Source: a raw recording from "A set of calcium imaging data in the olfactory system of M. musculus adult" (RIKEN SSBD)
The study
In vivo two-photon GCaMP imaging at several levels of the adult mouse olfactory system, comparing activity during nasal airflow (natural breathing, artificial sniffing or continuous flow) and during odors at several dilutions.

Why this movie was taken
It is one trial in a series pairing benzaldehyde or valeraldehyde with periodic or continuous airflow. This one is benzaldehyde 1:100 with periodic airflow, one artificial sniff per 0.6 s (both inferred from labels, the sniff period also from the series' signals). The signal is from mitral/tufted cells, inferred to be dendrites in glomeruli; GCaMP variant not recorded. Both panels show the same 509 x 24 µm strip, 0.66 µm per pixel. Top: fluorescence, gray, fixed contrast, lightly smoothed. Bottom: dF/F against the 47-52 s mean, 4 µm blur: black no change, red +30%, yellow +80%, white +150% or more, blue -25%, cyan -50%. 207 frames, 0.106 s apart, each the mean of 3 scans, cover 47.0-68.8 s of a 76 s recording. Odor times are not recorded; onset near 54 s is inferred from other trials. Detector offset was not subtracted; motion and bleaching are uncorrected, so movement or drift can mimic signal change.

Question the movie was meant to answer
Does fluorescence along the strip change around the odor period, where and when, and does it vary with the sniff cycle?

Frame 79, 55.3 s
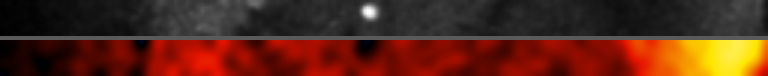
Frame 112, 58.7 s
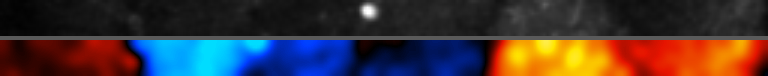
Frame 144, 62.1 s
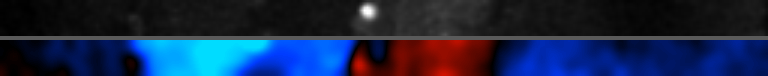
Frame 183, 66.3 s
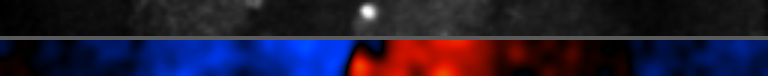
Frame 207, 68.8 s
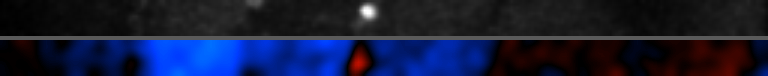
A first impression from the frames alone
A glomerulus fires harder after benzaldehyde than during it, building over three sniffs and then declining. Seen: these tufts fire once at odor onset (about +75%) and are near or below their mean at the sampled frames from 56.3 to 60.7 s. They then burst at about +75% (61.3 s), +100% (61.9 s) and +120% (62.5 s), and weaken to about +40% by the end. The notes say continuous-airflow trials show no rebound, so air pulses are needed. Inference: either release from odor-time inhibition or sensory block, or a non-monotonic concentration response, in which 1:100 is too strong and the falling odor tail crosses the effective range. The growth over successive sniffs fits a recovering or falling process better than a simple off switch.

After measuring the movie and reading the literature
Glomerulus responds more strongly after benzaldehyde than during it
In two trials from what looks like one mouse field, one cluster of output dendrites in the smell-processing olfactory bulb gave shrinking pulses while strong benzaldehyde was sniffed, then pulses about two and a half times larger on the sniffs after the odor stopped, fading over about seven seconds.

The cause cannot be established from these files: odor at the nose, sniff timing, blanks and weaker dilutions are missing. What is seen is that one benzaldehyde-sensitive glomerulus is excited less and less by strong odor, then more strongly by the sniffs that follow, in 2 of 2 benzaldehyde periodic trials, apparently from one field.

It gives about +75% on the first three odor sniffs, declining to 32-44%, then 76, 101 and 125% on successive sniffs after odor, fading to 39% by 68.5 s. All 8 of 8 early post-odor sniffs exceed the late-odor peaks in both trials; against the first odor peaks it is 8 of 8 and 6 of 8. The mean ratio to late odor is about 2.6-fold. The first reader's 'fires once' is wrong: stills from 56.3 to 60.7 s fell on troughs of the sniff cycle. The build-up is real by per-sniff area (25, 47, 54, then flat), mostly in its first step.

Valeraldehyde drives the same glomerulus at about 130-140% without decline or after-response (2 of 2 trials). Under continuous flow, benzaldehyde drives it at 107-141% throughout and leaves it about 20% below baseline (1 trial). Three-scan averaging, excerpting, drift and normalization do not produce the ratio.

I infer that lingering benzaldehyde is still sniffed while sensitivity recovers (about 55%). Before odor this glomerulus peaks at only 5-14%; a neighbour almost indifferent to air but driven by benzaldehyde also pulses afterwards, at 30-39%. Pulse phases of six regions gather after benzaldehyde (R 0.4 to 0.98) but not valeraldehyde. Recovery is staggered across glomeruli.

Several measurements go against this. Post-odor phase is 0.3-0.5 cycle from odor-time phase, and the airflow-driven glomerulus does not return to its old phase, so a sniff-clock change may coexist. The neighbour grows as residue should fall. Two other benzaldehyde-driven regions show little tail. Continuous flow leaves no after-response. Rebound or disinhibition remains possible (about 25%).

The source paper was not found; the file name suggests that it plots this series. Nearest in print, opened: mitral/tufted glomeruli that respond less at higher concentrations, benzaldehyde among the odors tested (PMC11908152), and OFF and rebound responses in juxtaglomerular cells (PMC3578271). Left as new is the sniff-by-sniff reversal, larger after than late in the odor, in one glomerulus. Most mitral/tufted cells sensitive to concentration change fire less on downward steps (PMC6397952). I rate this a reproducible new case of a known kind.

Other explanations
(a) Post-inhibitory rebound or disinhibited airflow response, about 25%. For: A and B are suppressed; C dips to -24% before the burst; needs air pulses. Against: C is still excited on each odor sniff, the after-response is ten times the airflow response, D had almost none to disinhibit, and no rebound follows the -20% dip in trial 81 (though nothing pulses there). Untested.

(b) Lateral release when D and E stop, about 10% as sole cause. For: C's burst begins as they stop. Against: E and C fire strongly together to valeraldehyde, and C, D and E together under continuous benzaldehyde, without attenuation of C. Untested.

(c) Valve or sniff-clock change at odor off, about 8% as sole cause. For: the phase change, the delayed sniff at about 60.9 s, and the incomplete phase return of A and E. Against: period stays 0.60 s; absent in 2 of 2 valeraldehyde periodic trials; a clock change would not explain a selective C amplitude. It may coexist with the main explanation. No sniff trace exists to test it.

(d) Motion, focus, projection, averaging or excerpting, about 2%. Each frame averages 3 scans at 0.106 s (about 5.7 frames per sniff), which can alter single peaks and phases, but per-sniff areas agree. The excerpt ends at 68.8 s of 76, so the final return is unseen, not created. dF/F uses the same baseline for odor and after, so normalization cannot make the ratio; unsubtracted offset makes percentages too small. The colour-map ceiling (150%) may clip valeraldehyde, not C after benzaldehyde.

(e) Sampling alias produced the 'silent during odor' statement. Shown.

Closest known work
Nearest: PMC11908152 (passages read). Same: mitral/tufted glomeruli, benzaldehyde among the odors; nearly half respond less at higher concentration, attributed to inter- and intraglomerular inhibition. Differs: static concentrations, no after-odor response in the passages read, and it says the decrease is not rapid adaptation, whereas C declines over about 5 sniffs. Left as new: a larger response after than late in the odor, sniff by sniff, in one glomerulus, requiring (in the trials seen) pulsed air and benzaldehyde.

PMC3578271 (passages read). Same: OFF responses, and rebound above baseline in odor-inhibited juxtaglomerular neurons. Differs: interneuron somata, no several-second sniff-locked build-up in the passages read.

PMC6397952 (passages read). Same: mitral/tufted cells signal concentration steps between sniffs. Differs: 46 of 49 follow the direction of change, opposite in sign to C.

PMC8059884 (passages read). Same: adapting, facilitating and biphasic glutamate input to tufts, more adaptation at high concentration. Differs: no larger-after-than-during response in the passages read.

PMC7198493 (passages read): mouse receptor neurons lacking OMP are silenced by depolarization, heterozygous ones keep firing; a candidate mechanism only.

PMC8127944 (passages read): cites tufted-cell excitatory rebound after inhibition.

PMC7335155, PMC12236928, PMC4585128 and PMC3027679 were opened; no offset or rebound match in the keyword searches.

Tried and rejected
Rejected: motion (soma tracking), clipping and duplicated frames, colour-map misreading (gray check), frame-sampling of the growth (per-sniff area, 5 window starts and harmonic amplitude), and 'silent during odor' (alias). Plain return of the airflow response was judged unlikely from amplitude, phase and D. Clock reset: free-period and phase fits keep 0.60 s but cannot exclude a phase reset. My first report overstated two points, now narrowed: post-odor beats early odor peaks in only 6 of 8 sniffs in trial 82, and Z's post-odor pulses are twice pre-odor only for the first 2.5 s (modulation 10.6, 6.9, 5.2 vs 5.4). Two searches for afterimage and sensory-inhibition papers did not return the targets.

